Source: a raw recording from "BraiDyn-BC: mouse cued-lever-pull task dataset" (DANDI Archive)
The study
Wide-field calcium imaging of mouse dorsal cortex over 15 sessions, in which water-restricted, head-fixed mice learn to pull a lever with the right forelimb within 1 s of a tone and hold it for water.

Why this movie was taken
One of many routine recordings, not chosen for its content; it may be uneventful. Awake female VG1-GC#52 (VGluT1-Cre::Ai162, 122 days), training day 10. GCaMP6s in excitatory neurons reports population activity, not single cells, through intact skull. Left panel: blue-excited fluorescence. Right: blue minus violet dF/F against each pixel's 25th percentile in the clip, -4.8% (black) to +22.2% (white); some vessel signal remains. Olfactory bulbs top, visual cortex bottom, left hemisphere left. 199 frames, 0-59.4 s, 0.3 s apart, each averaging 9 raw frames, so faster changes blur. Motion-corrected by the authors; no scale. Tones with successful pull: 3.8, 40.7 s (water 4.1, 40.9); with too short a pull: 15.7, 21.1, 35.2 s. Lever pulls: 3.9-5.6, 8.1-8.7, 10.7-11.0, 16.4, 21.5, 25.7-26.2, 30.2-30.7, 35.3-35.9, 40.7-42.2, 42.9, 43.5-43.7, 45.7-46.4, 49.2-49.5, 51.4-51.7, 56.4-57.1 s. Licks accompany most pulls; also 14.3-14.7 s.

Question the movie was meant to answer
Does activity across the dorsal cortex change around tones, pulls, licks and water, and if so where and when?

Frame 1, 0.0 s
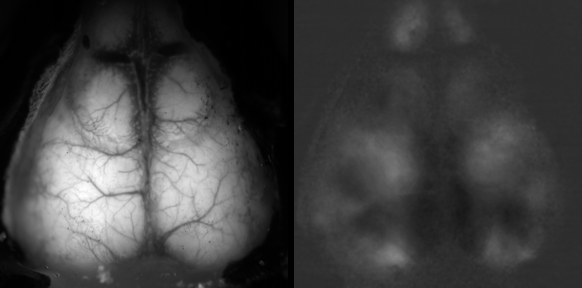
The excitatory neurons of both dorsal hemispheres are already active, unevenly, 3.8 s before the first tone and with no pull or lick logged. GCaMP6s brightens when spiking and synaptic input raise calcium, so each pixel pools many cells and their processes, and the sensor's slow decay means this pattern may partly reflect earlier activity.

Through the skull we see the olfactory bulbs, then frontal motor cortex, somatosensory cortex behind and lateral to it, retrosplenial cortex along the midline, and visual cortex at the back. In other mouse work, callosal and shared thalamic inputs keep the hemispheres coordinated, while movement and arousal drive much of the cortex. The left motor and somatosensory forelimb areas serve the right paw that pulls. The movie tests how tone, pull, licking and water engage these areas on training day 10.

At this moment, roughly matching patches in the two hemispheres, probably limb and trunk somatosensory cortex, sit modestly above their own low baseline, as do posterior medial visual areas and the olfactory bulbs. Retrosplenial cortex is at or slightly below baseline, and frontal motor cortex is only weakly raised. This fits an awake animal between actions. The load sensor reads near-stillness around this time (0.1 of the session average), so the somatosensory patches are more likely the trace of earlier movement than a posture change now, although residual vessel signal could contribute.

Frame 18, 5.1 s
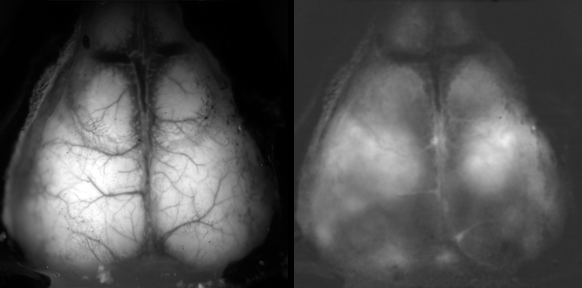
The cortex has switched from a still, waiting state broken by brief separate flares to a broad, bilateral state of action. The body is almost motionless before the pull (load sensor 0.1-0.3 of average), yet visual cortex fires on both sides at 0.6 s, rising about 15% in one sample, and retrosplenial cortex builds until 1.2 s. Medial frontal and retrosplenial cortex are raised around 2.1-2.4 s while limb and trunk somatosensory cortex sinks, staying lowest around 3.0-3.3 s. Frontal motor cortex flares at 2.7 s, a second before the tone, and visual cortex flares again at 3.6 s. In other mouse work, large bilateral fluctuations occur without stimuli or overt behaviour (PMC6510533).

From 3.9 s, the sample holding pull onset, frontal motor cortex leads on both sides and peaks by 4.2 s, probably combining forelimb drive with licking, which starts at 4.0 s. Most of this rise is present before the water at 4.1 s could act, so reward is unlikely to start it, although tone, pull and licking cannot be separated. By 5.1 s, with the lever still held, frontal activity has eased and somatosensory cortex dominates, consistent with touch and proprioceptive feedback plus posture. A one-paw command alone would favour the left hemisphere; this near-symmetry suggests whole-body movement and arousal contribute. The bright midline vessels are probably residual blood or motion signal.

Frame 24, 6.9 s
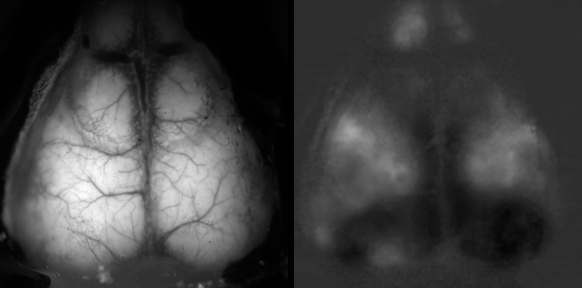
After the lever is released at 5.6 s, the cortex winds down unevenly. Frontal motor cortex eases gradually and is near its low baseline by about 6.6 s, as expected once the drive to pull and hold ends, with GCaMP6s decay adding a lag. Somatosensory cortex also fades but stays active on both sides, even though the load sensor is almost still from 6 s (0.1 of average) and no lick is logged after 5.6 s. Sensor decay, small paw or facial movements that the load sensor misses, or internally sustained activity are therefore likelier causes than posture. A left anterolateral patch, possibly forelimb or mouth cortex, recovers slightly by 6.9 s, which decay alone would not produce.

Meanwhile, visual cortex drops below baseline, first on the right during the hold and then more widely, and retrosplenial cortex follows; a left posterior medial patch holds out. This could reflect less excitatory drive, though residual blood signal may exaggerate it. The olfactory bulbs rise on both sides around 6 s, which may be sniffing around the reward; they look stronger on the left partly because the dimmer right bulb is damped in this measure. The midline vessel signal disappears between 5.7 and 6.0 s while neighbouring somatosensory cortex stays active, supporting a blood or motion origin.

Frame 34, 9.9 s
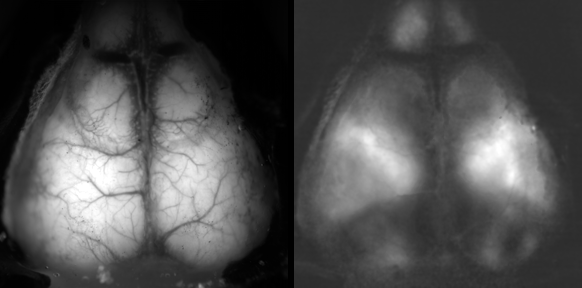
An unrewarded pull at 8.1-8.7 s, with no tone, reactivates much of the cortex, so neither cue nor water is needed for a broad response. Until 7.8 s the network was still winding down: somatosensory activity faded to a small left anterolateral focus and a weaker right patch, with retrosplenial and much of visual cortex below baseline. By 8.4 s, mid-pull, frontal motor and somatosensory cortex have risen on both sides. Frontal cortex does not dominate as it did at 4.2 s, perhaps because reward-related licking is weaker.

Somatosensory cortex then keeps climbing to 9.9 s, over a second after release, while frontal activity levels off and slightly eases. Slow GCaMP6s decay cannot explain a continuing rise; ongoing limb, trunk or postural movement probably drives it, with arousal contributing. The olfactory bulbs also strengthen, possibly through sniffing. Visual cortex returns patchily towards or above baseline, whereas retrosplenial cortex stays low. The vessel flash at 8.4 s is gone by 9.0 s, again suggesting motion or blood artefact.

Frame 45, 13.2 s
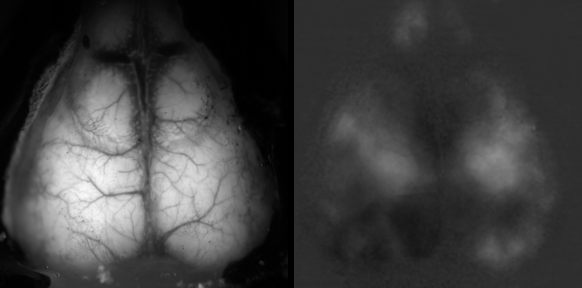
A second uncued, unrewarded pull (10.7-11.0 s) briefly re-excites a cortex that had begun to settle, and this time visual cortex joins strongly. At 10.5 s, somatosensory activity was easing and visual cortex had sunk, most deeply on the right. By 11.1-11.4 s, somatosensory cortex has rebounded on both sides, frontal motor cortex rises only modestly, and visual cortex flares, more on the right. The visual surge suggests arousal or an eye or face movement added to limb feedback; a change in visual input cannot be excluded. The olfactory bulbs fall as cortex rises, arguing against a uniform brightness artefact.

The network then winds down, fastest between 12.0 and 12.6 s, as expected when input stops and GCaMP6s decays. By 13.2 s frontal cortex is near baseline and retrosplenial cortex below it, leaving reduced bilateral somatosensory activity and a right posterior visual patch. The load sensor is back to 0.2 of average from 12 s, so this residue probably owes more to sensor decay, facial or visual input than to continuing posture changes.

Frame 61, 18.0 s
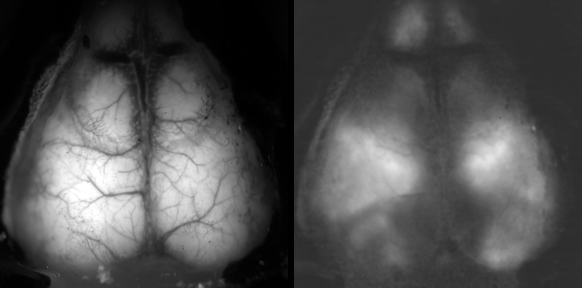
Two separate episodes drive the cortex here. By 14.1 s, just before the logged licks, right visual cortex flares far more than left, with a slight retrosplenial rise. Such one-sidedness points towards input to the left eye or an eye movement, rather than arousal alone. By 14.7 s, during licking, the flare recedes towards the back while somatosensory cortex surges bilaterally and frontal motor cortex rises modestly, then eases by 15.6 s.

The 15.7 s tone evokes no obvious broad rise: at 16.5 s, as the too-short pull occurs, somatosensory cortex is slightly weaker and visual cortex is below baseline on both sides. By 17.1 s, frontal and somatosensory cortex have rebounded; by 18.0 s, frontal activity has eased, somatosensory cortex stays high and visual cortex has recovered, most on the right. Activity this long after a brief, unrewarded pull probably reflects continuing movement. Lateral spread into probable whisker cortex, alongside stronger olfactory bulbs, suggests whisking and sniffing, perhaps searching for missing water.

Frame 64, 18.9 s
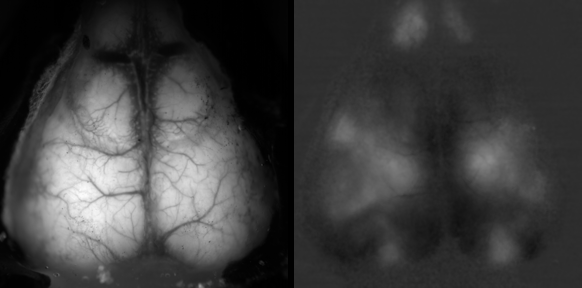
The cortex is winding down from its post-pull surge, with no tone, pull or lick logged in this interval. This supports the idea that unlogged movement sustained the 18.0 s activity and is now subsiding. Somatosensory cortex fades steadily, the left side slightly ahead of the right, and the lateral spread into probable whisker cortex weakens too. What remains is a right limb or trunk core, a weaker left counterpart and the left anterolateral forelimb or mouth focus that also outlasted the first pull. Reduced sensory drive probably sets this pace, with GCaMP6s decay smoothing it.

By 18.9 s frontal motor cortex is around or slightly below baseline, and retrosplenial and most visual cortex lie below it, perhaps exaggerated by residual blood signal. Visual activity shrinks to a posterior patch on each side, so the right-sided bias largely disappears. The olfactory bulbs dim much less than cortex, compatible with continued sniffing and against a simple global brightness loss.

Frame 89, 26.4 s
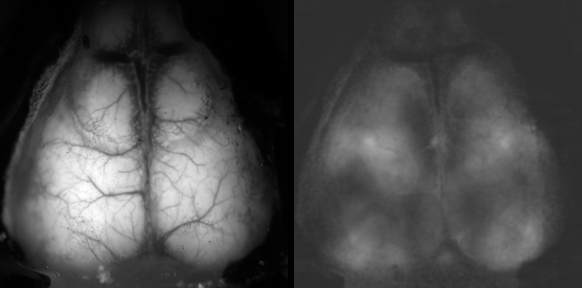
Visual cortex first fires a synchronous volley, then the cortex twice swings from a midline-weighted lull into a broad action state, once around a cued pull and once around an uncued one. At 19.2 s visual cortex rises on both sides by about 12% in a single sample, with no tone, pull or lick logged, and retrosplenial cortex rises with it. A blink, eye movement or spontaneous volley could do this. By 20.1 s visual cortex has sunk deeply on both sides and somatosensory cortex has fallen below baseline. Retrosplenial cortex rises by 21.3 s, after the tone and before the brief pull registers, while lateral somatosensory and visual cortex stay low and frontal cortex is only slightly raised. A sharper version, with medial frontal cortex clearly active, precedes the uncued pull at 24.9 s, so this opposition, also seen before the first tone, does not require a cue; it may reflect quiet waiting.

By 22.8 s somatosensory cortex and the olfactory bulbs are strongly active, over a second after the pull, again suggesting continued movement and sniffing. This falls away by 24.0 s, leaving visual patches, stronger on the right. By 26.4 s, just after the next pull, frontal, somatosensory and visual cortex are all raised, but the bulbs only weakly. A slightly stronger left somatomotor focus fits right-paw use, within a largely bilateral response.

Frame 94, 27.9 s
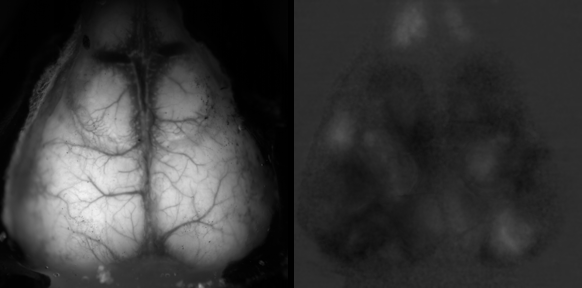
The cortex completes a shorter action cycle here: frontal motor drive ends first, body-sensory activity peaks, then the whole network shuts down. Frontal motor cortex is already falling by 26.7 s and nears baseline by 27.3 s, while limb and trunk somatosensory cortex climbs on both sides to a peak around 26.7-27.0 s, over half a second after lever release. That order fits a motor command followed by touch and proprioceptive feedback, probably including posture adjustments.

Somatosensory cortex then collapses, steeply from 27.3 to 27.9 s, suggesting that movement stopped; a delayed blood-volume rise, imperfectly removed, may deepen the drop below baseline. The left anterolateral forelimb or mouth focus again outlasts its neighbours. Visual cortex fades on both sides, but a right posterior patch partly recovers by 27.9 s, perhaps a separate visual or eye-related input. The olfactory bulbs rise as frontal cortex falls and stay active, strongest on the left, consistent with sniffing after the unrewarded pull.

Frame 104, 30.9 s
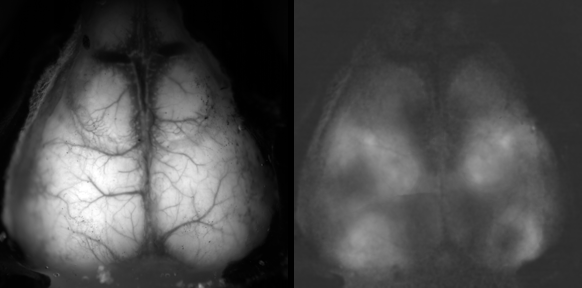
The cortex passes through another somatomotor lull and then re-enters an action state around the uncued pull at 30.2-30.7 s. Limb and trunk somatosensory cortex sinks far below baseline on both sides by 28.8 s and stays low until 30.0 s, while medial frontal and retrosplenial cortex recover from 29.4 s, repeating the opposition seen before earlier pulls.

Visual cortex follows its own timing. Activity is first stronger on the right, then shifts left by 29.4-30.0 s as a probable right primary visual core drops below baseline inside an active lateral rim. This argues against arousal alone and suggests eye movement or changing visual input, although blood signal may deepen the core.

At 30.3 s, frontal and lateral somatosensory cortex have risen while the limb and trunk cores lag; by 30.9 s those cores surge bilaterally, consistent with movement feedback following motor drive. The olfactory bulbs fall sharply by 28.5 s and are only back to about baseline by 30.9 s, so they do not rise while the lever is being pulled.

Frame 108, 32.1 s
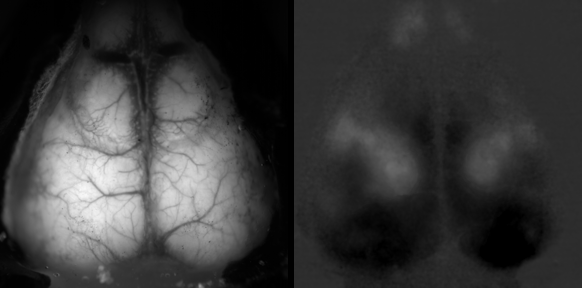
Body-sensory cortex outlasts the motor drive again, while visual cortex shuts down abruptly. Limb and trunk somatosensory cortex peaks on both sides around 31.2 s, half a second after lever release, then fades gradually. Frontal motor cortex is near baseline by 31.5-31.8 s. This is consistent with continuing touch, proprioceptive and postural input after the pull command ends. The left anterolateral focus declines more slowly than after the previous pull, and by 32.1 s it and the medial limb or trunk cores are what remains, so the aftermath probably involves forelimb or mouth as well as hindlimb or trunk.

Visual cortex falls from well above baseline to far below it between 31.2 and 31.8 s, deepest on the right, and retrosplenial and medial frontal cortex sink too. Lost visual drive or active suppression could contribute, with residual blood signal probably deepening the drop.

The olfactory bulbs light up from 31.2 s, left stronger, then ease. They follow this pull with a delay of about a second, perhaps as sniffing once the lever is let go.

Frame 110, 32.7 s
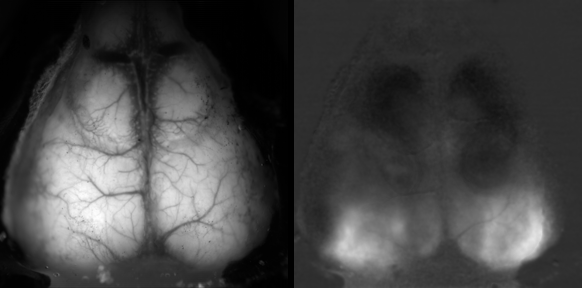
Visual cortex ignites on both sides within a single 0.3 s sample, swinging from far below baseline at 32.1 s to the strongest activity in view at 32.4 s. No tone, pull or lick is logged here. So fast a rise fits a synchronous excitatory volley better than a slow blood change. Probable triggers are an eye movement, a blink or new visual input; rebound from the preceding quiet state is also possible. The response begins strongest in right lateral visual cortex, then eases slightly there by 32.7 s as medial visual and retrosplenial cortex rise, suggesting that activity spreads medially.

Body-sensory cortex shuts down at the same time: the right limb or trunk core falls below baseline, the left to about baseline, and the left anterolateral focus fades. Frontal motor cortex sinks below baseline on both sides and the olfactory bulbs go quiet, probably because movement and sniffing have subsided. This opposition argues against general arousal as the sole cause.

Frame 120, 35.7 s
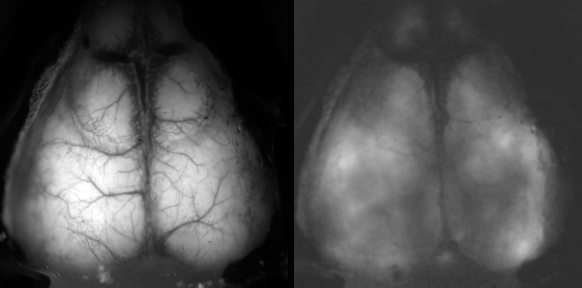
The cortex settles into another deep somatomotor lull, then swings to a broad action state around the cued, too-short pull. By 33.3 s the visual flare has faded laterally while medial visual, retrosplenial and medial frontal cortex rise, supporting the medial spread suggested earlier. Lateral frontal and somatosensory cortex sink on both sides. Visual cortex then falls below baseline, first in a right posterior core and by 34.2 s on both sides; lost drive after the flare, suppression or delayed blood signal could contribute.

Frontal cortex recovers to just above baseline by 34.5-34.8 s, before the tone, perhaps reflecting preparation or unlogged movement. At 35.1 s, a sample that may include tone and pull onset, retrosplenial, medial frontal and visual cortex lead, lateral frontal cortex has not moved, and the limb and trunk cores have only climbed back to baseline. By 35.7 s somatosensory cortex is strongly active on both sides, most in a left lateral focus, probably face or mouth, and a right forelimb focus, and the olfactory bulbs have switched from below to above baseline. A right lateral band may reflect whisker or auditory input, although its sharp edge suggests some motion artefact.

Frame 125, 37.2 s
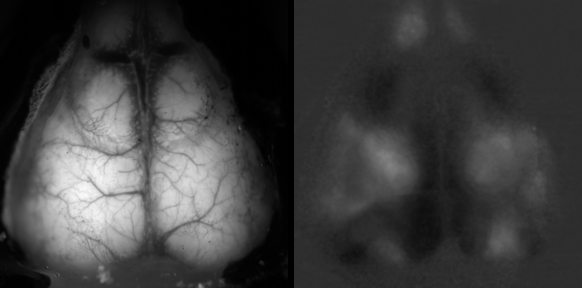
Excitatory drive retreats from the broad action state into body-sensory cortex after the lever is released at 35.9 s. Frontal motor cortex is still active at 36.0 s, has lost most of its activity by 36.6 s, reaches baseline at 36.9 s and is below it anterolaterally on both sides by 37.2 s, repeating the early end of motor drive.

Somatosensory activity shifts from the left lateral face or mouth focus and the forelimb patches towards the medial limb or trunk cores by 36.3-36.6 s, and these cores then fade more slowly than the anterolateral foci. This probably reflects the aftermath passing from pull feedback to posture, as the load sensor still records above-average movement at 36-38 s. On the left, a dimmer patch inside the active rim may be whisker cortex, less engaged than its neighbours.

Retrosplenial cortex sinks steadily. Visual cortex falls too, but a right posterior patch rebrightens by 37.2 s, a separate visual or eye-related input rather than slow sensor decay. The olfactory bulbs strengthen, left more, as cortex dims, consistent with sniffing after the unrewarded pull. The right lateral band loses its sharp edge yet leaves a weak patch, so some of it was probably neural.

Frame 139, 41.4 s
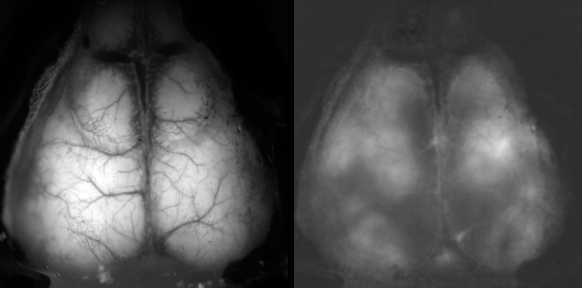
The cortex swings from a global trough through its quiet-waiting pattern into a second rewarded action state. Body-sensory activity and the olfactory bulbs fade by 37.8 s, and by 38.4 s almost the whole dorsal cortex, midline included, lies below baseline. Frontal motor cortex then rises on both sides within one sample at 38.7 s, with no pull or lick, and medial frontal and retrosplenial cortex join by 39.3 s while the limb and trunk cores stay far below baseline. Frontal activity eases by 39.9 s, so it is not a steady ramp of preparation for the tone. Retrosplenial cortex instead builds from 40.2 s, before the tone, to about 9% at 40.5 s, a sample that also includes tone and pull onset, with the limb and trunk cores still low. That rise could reflect anticipation, arousal or midline blood signal.

At 40.8 s, around pull onset and water, almost the whole dorsal cortex is raised, including the formerly silent cores. Arousal probably adds to motor drive; bright midline vessels indicate some blood or motion signal, but near-baseline bulbs argue against a purely global artefact. By 41.4 s, with the lever held and licking continuing, somatosensory cortex dominates and retrosplenial cortex eases. The strongest focus is right-sided, ipsilateral to the pulling paw, suggesting left-limb bracing or posture beyond the pull itself.

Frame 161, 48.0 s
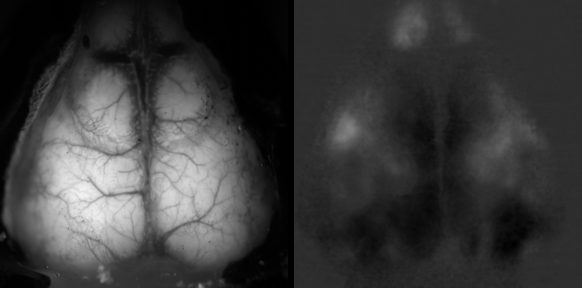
Drinking, body movement and repeated pulling keep body-sensory cortex engaged for several seconds after reward, before the network shuts down. By 42.6 s, just after the long rewarded hold, limb and trunk cores are intensely active on both sides, at the top of the measured range, while frontal motor cortex eases. They remain high at 43.5 s. Licks are logged throughout until 43.7 s and the load sensor records three times average movement at 42-44 s, so feedback from licking, posture and the further pulls probably sustains them. The right-sided focus at 41.4 s has become nearly symmetric, weakening the left-limb bracing idea. The olfactory bulbs have also switched on, perhaps as sniffing.

By 44.7 s activity has spread into lateral and visual cortex, where a right band from lateral somatosensory to posterior visual cortex matches or exceeds the fading limb cores. During the uncued pull, at 45.9 s, frontal cortex rises slightly and the bulbs dim; by 46.8 s, after release, the cores surge again, with visual activity now favouring the left. Midline vessels brighten in both holds, suggesting pull-linked motion or blood signal.

By 48.0 s visual, retrosplenial and medial frontal cortex lie below baseline, with right visual cortex deepest. The left anterolateral focus and bulbs outlast them, consistent with residual paw or mouth movement and sniffing.

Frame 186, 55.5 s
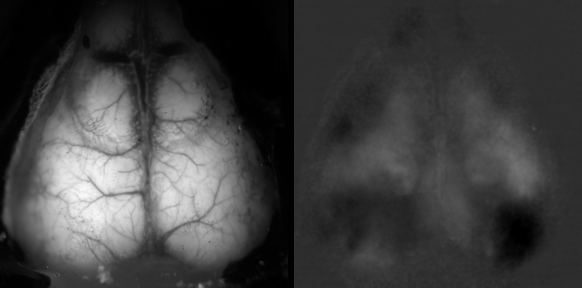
Two brief uncued pulls each arrive with a visual flare and are each followed by body-sensory activity. At 48.9 s, just before the pull at 49.2 s, right visual cortex flares far more than left; it is still bright as frontal motor cortex rises modestly and the limb and trunk cores lag. Those cores peak at 49.8-50.1 s, about 9% above baseline, and by 50.4 s the olfactory bulbs have strengthened and right visual cortex is below baseline.

Visual cortex starts rising again at 51.3 s and is intensely active bilaterally at 51.6 s, during the second pull. The cores are then only just above baseline, but they reach 6-8% by 52.2 s, half a second after release. They therefore follow this pull with the usual delay, only more weakly. By 53.1 s visual cortex is deeply below baseline. A narrow left limb or trunk focus, stronger than its right counterpart, persists at about 5% until 55.5 s although the body is nearly still from 54 s, perhaps from steady right-limb contact or muscle tone. The right visual core is still low at 55.5 s; such slow recovery suggests delayed blood signal plus reduced drive or suppression.

The bulbs go quiet by 54.3 s as retrosplenial cortex recovers. By 55.5 s, before the next pull, medial frontal and right lateral somatosensory cortex rise, perhaps with whisking or preparation, while the left anterolateral focus is low.

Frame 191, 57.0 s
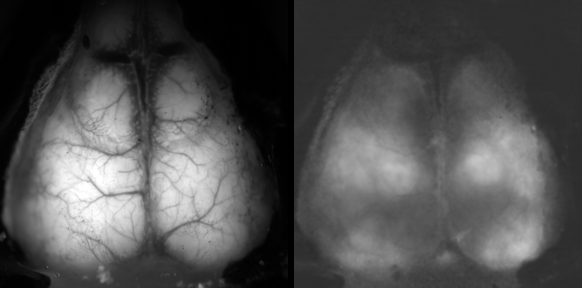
The cortex enters another broad action state around the uncued pull (56.4-57.1 s), but sensory areas engage in sequence. Right lateral somatosensory cortex, probably whisker cortex, strengthens from 55.8 s, before the pull, with a weaker left counterpart by 56.1 s. This fits whisking or an early posture change better than pull feedback. Retrosplenial cortex also rises bilaterally from 55.8 s, peaks around pull onset at 56.4-56.7 s, and then begins to ease as action takes over.

Limb and trunk cores stay modest until 56.4 s, then surge on both sides by 56.7-57.0 s while the lever is still held. The lag suggests touch and proprioceptive input from the ongoing movement; frontal motor cortex rises only modestly. Right visual cortex goes from deeply below baseline to strongly active, ahead of the left, as in the 49.2 s flare, perhaps through eye movement or visual input plus arousal. The olfactory bulbs remain near baseline, so there is no sign of sniffing yet. Brightening of midline vessels and tissue outside the left cortex adds some motion or blood signal.

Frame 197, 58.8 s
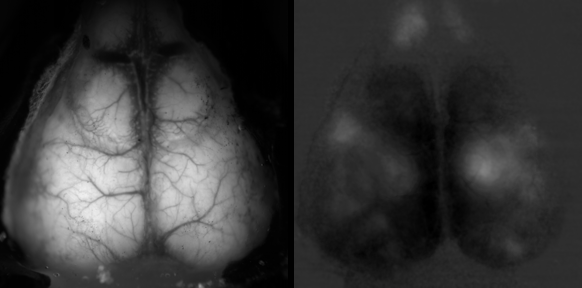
The cortex peaks around lever release (57.1 s), then shuts down in the order seen after earlier pulls. Frontal motor cortex strengthens on both sides at 57.3 s, more than the last note's "modest" rise suggested, but nears baseline by 58.2 s. Limb and trunk cores stay intensely active through 57.6-57.9 s, consistent with touch, proprioceptive and postural input outlasting motor drive.

From 57.9 s the whole network falls rapidly. By 58.8 s the left core has faded to about baseline while the right persists, perhaps from left-limb or trunk adjustment after the right-paw pull; the left anterolateral forelimb or mouth focus also outlasts its neighbours. Visual cortex shrinks to a small right posterior patch, and retrosplenial and frontal cortex sink far below baseline, probably through lost drive deepened by residual blood signal.

The olfactory bulbs switch on at 57.3-57.6 s, left stronger, and only ease by 58.8 s. This again fits sniffing after an unrewarded pull and argues against uniform dimming.

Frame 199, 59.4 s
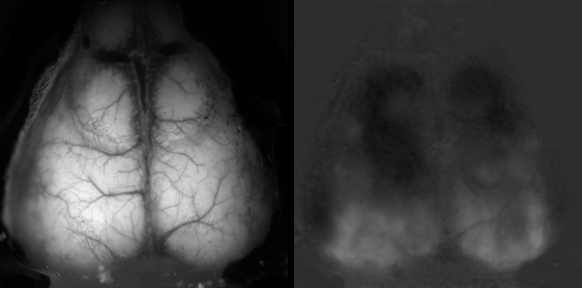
Visual cortex ignites on both sides within one 0.3 s sample, from mostly below baseline at 58.8 s to the strongest activity in view at 59.1 s, with no tone, pull or lick logged. It resembles the bilateral volleys at 0.6, 19.2 and 32.4 s. The last three come about 2 s after pulling or licking ends, as body-sensory activity and sniffing subside, but the releases at 26.2 and 35.9 s led to no such flare. This mouse also shows equally abrupt bilateral visual volleys in a rest recording while the lever is untouched, so neither pulling nor its end is needed. An eye movement or blink is possible: in mouse visual cortex, saccades combine retinal input with a pulvinar signal (PMC9534749). A spontaneous volley is equally possible.

By 59.4 s the flare has dimmed laterally while retrosplenial and medial frontal cortex recover towards or above baseline, again compatible with medial spread. A right posterior core dims inside its active rim.

Meanwhile the right limb or trunk core fades to about baseline, the left sinks below it, and the left anterolateral focus almost disappears. Lateral frontal cortex stays low and the olfactory bulbs go quiet, so general arousal alone cannot explain the flare.

